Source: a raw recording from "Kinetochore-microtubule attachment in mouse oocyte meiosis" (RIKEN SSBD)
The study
The authors ask how the stability of attachments between kinetochores and microtubules is regulated in space and time during meiosis I in mouse oocytes.

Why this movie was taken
It is one of several recordings of oocytes expressing the same two kinetochore markers; others cover about 5-6 h into meiosis I, or meiosis II. The folder name places this one in the first 5 h of meiosis I, but the exact stage at the first frame is not recorded. Left: confocal fluorescence, Hec1-mEGFP (green, outer kinetochore) and tdTomato-CENP-C (magenta, inner kinetochore). Right: transmitted light, middle plane. No drug or other treatment is stated; the meaning of "Nuf" in the file name is not explained. There are 15 frames about 19.5 min apart, 0 to 272.6 min; one is missing and black. The field is 27 µm, 0.060 µm per pixel. Fluorescence is a maximum projection of 17 planes 1.5 µm apart, so depth is lost and objects may overlap. Contrast is fixed for this movie, so a weak channel can show mostly background; bleaching is uncorrected. Whole-field jumps are probably re-centring. The record does not identify signal lying away from kinetochores.

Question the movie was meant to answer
Probably, where do the outer and inner kinetochore markers lie relative to each other, and does their arrangement change during this period?

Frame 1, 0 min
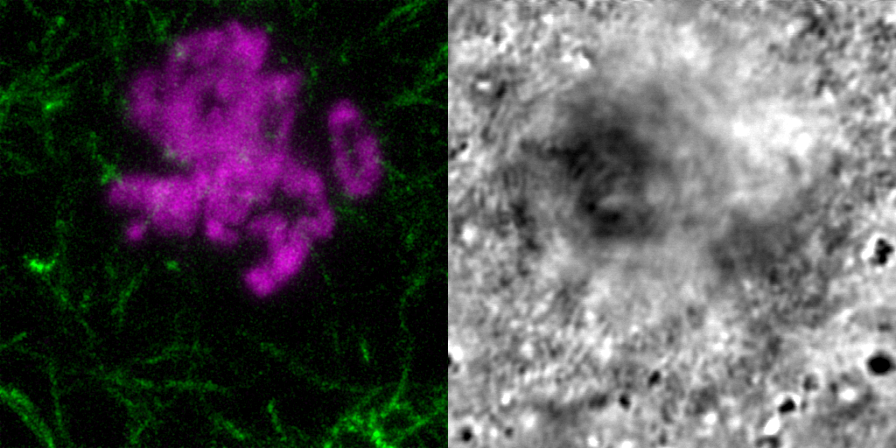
A mouse oocyte in meiosis I carries 20 bivalents, each a pair of homologous chromosomes held together by crossovers. After the nuclear envelope breaks down, microtubules normally organise around the chromosomes into a spindle without centrioles. Kinetochores must then catch microtubules so that homologues face opposite poles. CENP-C anchors the kinetochore to centromeric chromatin, and Hec1, in the Ndc80 complex with Nuf2, grips microtubules. Early attachments are known to be unstable and become firmer over hours, and the recording can test whether the two layers change their arrangement meanwhile.

Here the bivalents are condensed but crowded into an irregular mass about 15 µm long, neither aligned nor separated. One lies apart as a closed ring, the shape expected when crossovers join homologues on both arms. No nuclear boundary or spindle is evident, and the chromosomes sit in a smoother zone poor in granules, so this is probably soon after envelope breakdown.

The signal assigned to CENP-C covers whole chromosomes rather than paired centromere dots, and the Hec1 channel shows mainly filaments around the chromosomes, with faint specks over them. The filaments resemble microtubules, perhaps decorated by excess Hec1, but their identity is unconfirmed. Kinetochore layers therefore cannot be resolved yet.

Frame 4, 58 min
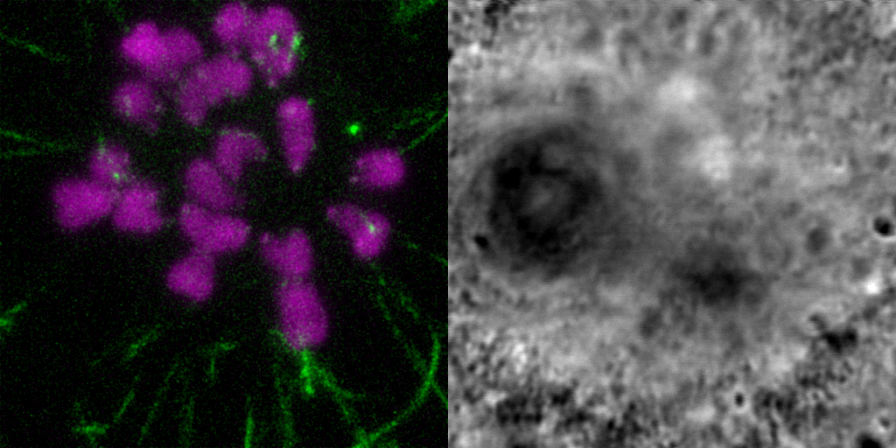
The bivalents are individualising: the crowded mass begins to open by 19 min and by 58 min has become separate, compact bodies about 3-4 µm across, spread over at least 20 µm and just reaching the edge of the field. Most of the separation falls after 19 min, across the missing time point. The lone ring has probably closed into a rounded body, as expected if condensation continues. Each body probably remains a joined homologue pair, and none is aligned.

The dispersal could reflect microtubules pushing bivalents outward, as known after envelope breakdown. Filaments lie mainly outside the group, some now radial, with one bundle meeting the outermost bivalent. The space between bivalents is nearly free of them but not of Hec1: a weak diffuse signal there has risen from no more than the surroundings at 0 min to nearly twice their level. Hec1 may be binding fine microtubules of a young spindle, or simply filling a zone that excludes organelles; an early, still partly closed nucleus is not excluded.

Hec1 now forms brighter specks and short streaks on a few bivalents, perhaps kinetochore loading or attached filaments. The CENP-C-assigned signal still fills chromosomes, so the layers remain unresolved.

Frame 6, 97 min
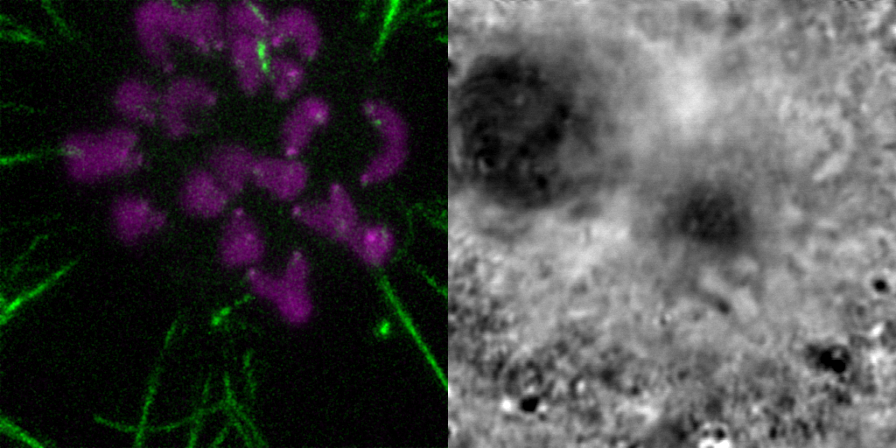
The bivalents are opening out while keeping their scattered arrangement. Between 58 and 97 min many compact bodies become horseshoes or V shapes, most clearly an outlying one that goes from rounded at 58 min to a C at 78 min and a longer crescent about 5 µm long at 97 min. Some of this could be rotation within the projection.

Faint specks now mark several tapered ends. Mouse chromosomes are telocentric, so these ends are where kinetochores should be, and the specks probably report outer-kinetochore Hec1; brighter CENP-C-assigned spots occur on a few bodies too. Homologous centromeres may be being pulled apart while crossovers hold the arms.

Many horns face the interior, with the bulk of the chromosome outside. This fits the prometaphase belt, in which chromosomes have moved over the surface of a spherical spindle toward the rim of its future equator [PMC12457643]. The space they surround holds diffuse Hec1 at over twice the level outside, so microtubules of a young spindle probably occupy it. The bright outer filaments are then a separate population and less certain as ordinary microtubules; at 78 min one pair even outlines a bivalent, but by 97 min only a short streak is left there. Alignment has not begun, and the two layers remain unresolved.

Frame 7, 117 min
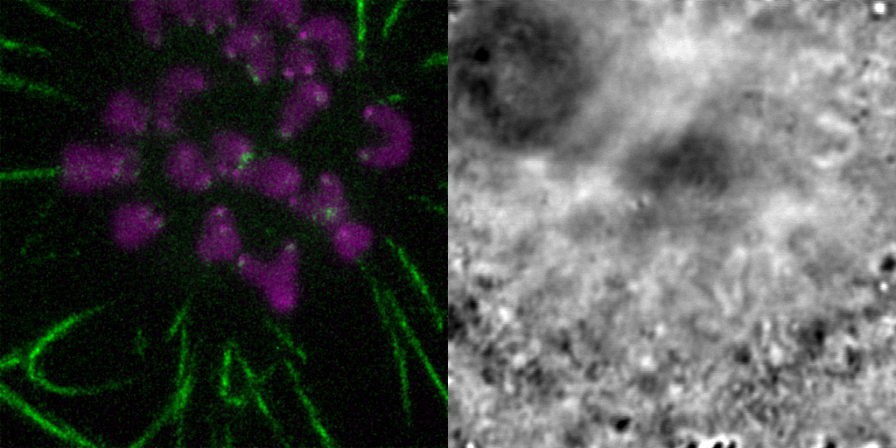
The bivalents hold their scattered, belt-like arrangement, with little net movement over these 20 min, which fits a prometaphase pause before alignment. Their shapes still change: the two ends of the outlying crescent come closer, from about 4.3 to 2.7 µm apart, curling it back into a C, while the V-shaped bivalent keeps its ends about 2.9 µm apart. Homologous centromeres are therefore not being drawn steadily apart; weak, changeable attachments would explain this, though rotation in the projection could too.

Specks now mark the tapered ends of more bivalents, often one per horn. This strengthens their reading as kinetochores, but the Hec1 and CENP-C layers still cannot be separated. The bright Hec1 streak on an upper bivalent has gone and another lies on a central one, so these streaks are transient and probably not stable kinetochore structures.

Outside, the filaments have rearranged, some now curved or hooked, while one still meets the outermost bivalent. Faint striations in transmitted light might be spindle fibres, but defocus could produce them.

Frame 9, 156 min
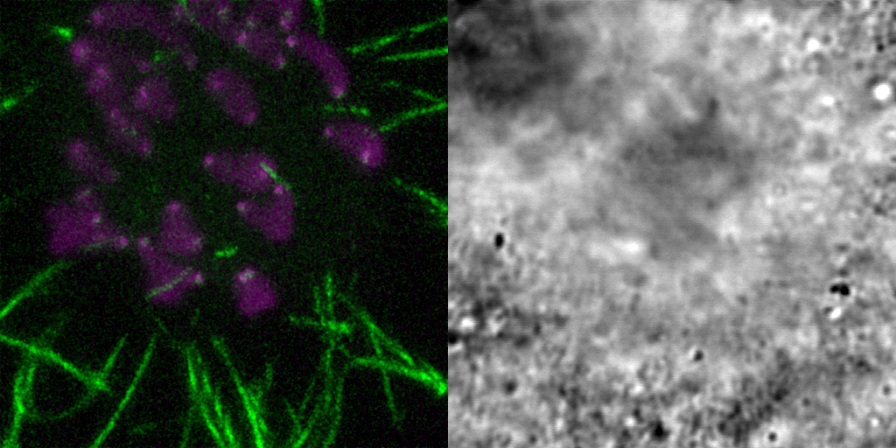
Some bivalents are probably beginning to come under tension, although the group is still unaligned. At 136 min most are still compact, V-shaped or curved, and the outlying C has become a rounded body with one pointed end toward the interior. By 156 min this bivalent and several others are elongated, about 3.5-4 µm long, with specks at or near opposite ends and roughly similar slants. Opposing pulls on homologous centromeres, held together by crossovers, would produce this and suggest an emerging spindle axis. Rotation could mimic it, and some lower bivalents keep their horned or triangular shapes.

CENP-C-assigned dots now stand out at many tips above a dimmer chromosome-wide signal, roughly coinciding with faint Hec1. This supports kinetochores at the tips. Since 117 min the chromosome-wide signal has fallen by about a fifth while the dots keep their contrast, so bleaching, which should dim both, is not the whole reason; excess protein may be leaving the arms. The two layers still appear superimposed.

Outside the group the bright Hec1 filaments thicken and bundle, spreading over half again to twice the area they held at 136 min, though some may have come into the imaged volume. Short Hec1 streaks also lie between and across bivalents, in different places at 136 and 156 min, but most do not end at paired kinetochores, so they cannot be taken as attachment fibres.

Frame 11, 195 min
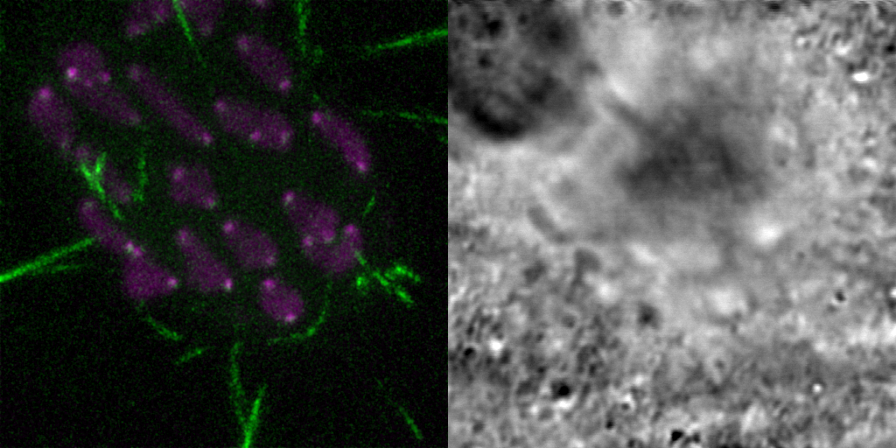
Most bivalents now appear stretched between opposing pulls along one shared axis, so the tension suspected at 156 min has probably spread. At 175 min the group is still mixed: one rod already reaches nearly 6 µm, but the outlying bivalent has become rounded again, while the lowest is a U with both tips facing the interior. By 195 min the outlier is elongated along the common slant; the lowest has turned to place its CENP-C-assigned dots at opposite ends along it, but stays compact, with its tips only about 2.5 µm apart. Three quarters of the bivalents whose tips can be paired lie within 20° of one axis. Rotation alone is unlikely to orient so many alike; probably homologous kinetochores are increasingly attaching to opposite poles. The outlier's relapse fits attachments that are still reversible.

Biorientation appears to precede alignment, since the bivalents remain staggered over roughly 17 µm along that axis. Stretching before final alignment is the order described in mouse oocytes [PMC12457643].

At 175 min thick Hec1 filaments touch several bivalents, one hooked at the outlier's tip. By 195 min they cover less than half the outer area and few meet tips, although some may have left the imaged volume. The shared stretch therefore spreads as they wane, which weakens them as its source, while diffuse Hec1 among the bivalents, now about three times the level outside, fits a spindle. Hec1 and CENP-C remain unresolved as separate layers.

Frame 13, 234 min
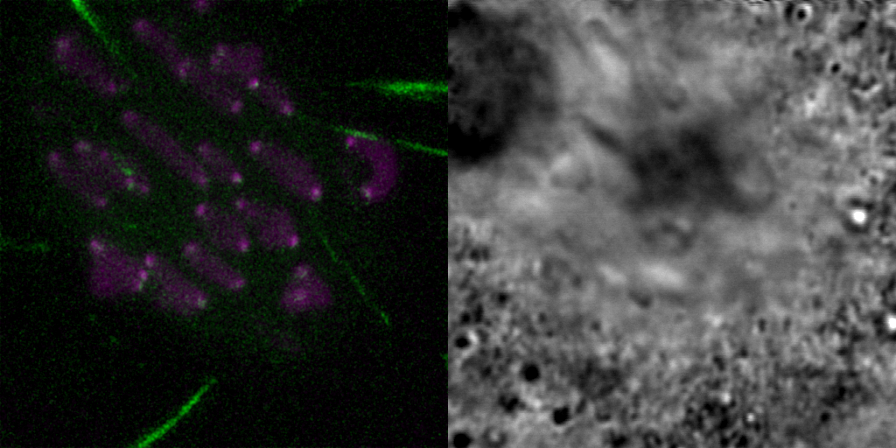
Most bivalents probably remain bioriented, with opposing pulls now sustained rather than momentary. Their shared slant persists at 214 and sharpens by 234 min, with CENP-C-assigned dots at opposite ends. The longest still spans about 6 µm and matches a dark rod in transmitted light. This persistence further weakens rotation as the explanation.

The stretch is not universal. By 214 min a C-shaped bivalent lies at the edge of the group, and at 234 min it has a wider crescent with both tips toward the interior, their separation up from about 2 to 3 µm. It sits at the border of the diffuse Hec1 zone, so its homologous kinetochores may be pulled to the same side, or attached only loosely at the spindle surface. A triangular bivalent at the opposite edge is different: its broad body bulges outward, yet its tip dots lie about 3.5 µm apart along the common slant, as far as in a typical stretched bivalent, so its centromeres may already be opposed.

No plate has formed: the centres still span roughly 18 µm along the common axis. Hec1 filaments that crossed or met bivalents at 214 min have mostly gone or moved by 234 min while the stretch persists, so they are unlikely to sustain the tension. The two kinetochore layers still overlap at the tips.

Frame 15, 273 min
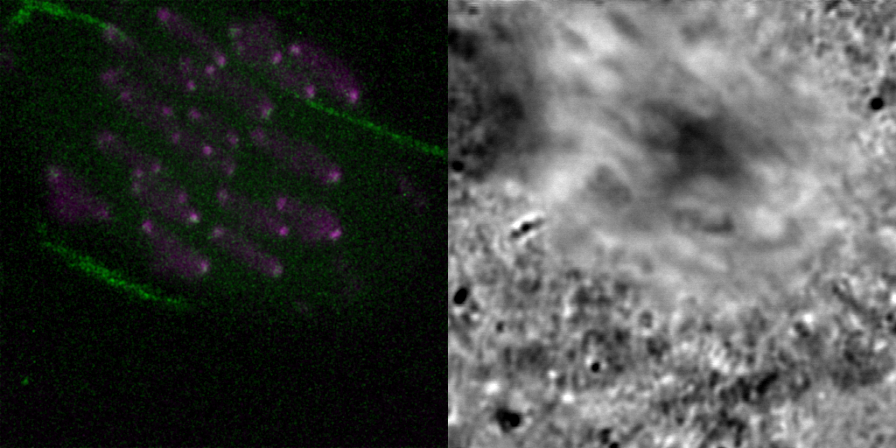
Most bivalents hold stable, opposing tension, and the last stragglers are probably being drawn in. By 253 min the crescent at the edge of the group is no longer visible, and elongated bivalents with the common slant lie near its expected place; the small compact body below it also appears replaced by a longer one. Loss of a reversible attachment followed by biorientation would explain this, but identity is uncertain after the re-centring. The triangular bivalent at the opposite edge stays broad at 273 min, but its tip dots are nearly 4 µm apart along the common slant, so it too is probably under opposing pulls.

Congression lags but has begun. Centres now span roughly 15 µm along the axis, and the group has narrowed along it without narrowing across it, as expected if bivalents move toward an equator; there is still no plate, and homologues remain joined. Faint streaks in transmitted light parallel the bivalents, and diffuse Hec1, having built up to about four times the level outside, fills and surrounds the group. Both are consistent with a spindle.

The few remaining outer Hec1 filaments again change place while the stretch persists. CENP-C-assigned dots stand out because the chromosome-wide signal dims while they do not, which simple bleaching would not produce. Hec1 at the tips overlaps them, so this recording shows kinetochores reorienting, without resolving the two layers.

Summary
In meiosis I, crossovers hold homologous chromosomes together as bivalents while their kinetochores capture microtubules. Opposing pulls on the two homologous centromeres then create tension. In this oocyte the bivalents start as a crowded mass at 0 min and are separate, compact bodies by 58 min. By 97 min many are horseshoes or Vs, often with their tips toward the interior, as in a prometaphase belt. Their shapes keep changing without lasting stretch until 136 min, probably because attachments are weak and reversible. At 156 min several elongate with specks near opposite ends. By 195 min most share one slant, and the longest reaches about 6 µm. This arrangement persists to 273 min, so most bivalents are probably bioriented. The spindle itself is not labelled, but diffuse Hec1 builds up among the bivalents, from about the outside level at 0 min to roughly four times it by the end, and probably marks the spindle region. A crescent at the edge at 234 min is gone by 253 min, perhaps bioriented. The group tightens along the shared axis after 234 min, but no plate forms and homologues stay joined, so tension precedes tight alignment.

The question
The movie answers this partly. At 0-58 min the CENP-C-assigned signal fills the chromosomes and Hec1 is mainly filamentous, so the two layers cannot be compared. Faint specks mark tapered ends from about 78 min. From 156 min, and best at 195 and 273 min, CENP-C-assigned dots sit at the tips with faint Hec1 roughly over them. The two markers therefore share the same kinetochores at this resolution. Comparing the two opposed ends of each bivalent gives no consistent outward offset of Hec1, while a sideways shift of about 0.08 µm is common to the tips and is probably channel misregistration. Which layer lies farther out, and whether their spacing changes, is thus not resolved. What clearly changes is where kinetochores lie: from obscured, to horn tips, to opposite ends of stretched bivalents.

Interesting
First, Hec1-bearing filaments surround the chromosomes, are most extensive at 156-175 min, and then thin out while the bivalents stretch. They could be cytoplasmic microtubules coated by excess Hec1, or assemblies of Hec1 itself. Two other oocytes with the same markers also have them, so they are not peculiar to this cell. I am confident that they change here, but not of their identity, and some may leave the imaged volume. Tubulin co-labelling, nocodazole and a lower Hec1 dose would test this.

Second, the CENP-C-assigned signal shifts from whole chromosomes to dots. Between 78 and 273 min the chromosome-wide part falls to less than half while the dots keep their contrast. Excess protein may leave the arms while kinetochores retain or gain theirs. Bleaching probably adds to the dimming but does not explain the shift alone: in a rapid recording of these markers at 5-6 h, dots and arms dim together. Unexposed oocytes fixed at matched times and stained for endogenous CENP-C would test this.

Third, a bivalent at the edge lags, with both tips inward at 234 min, whereas a triangular one opposite has its tips as far apart as typical stretched bivalents despite its broad body. The first may be attached to one pole or only to the spindle's side. Other work found that bivalents in the outer part of the spindle equator stretch later than inner ones [PMC12457643]. Confidence is moderate. Three-dimensional kinetochore tracking, followed by fixation for cold-stable microtubules, would show their attachments.

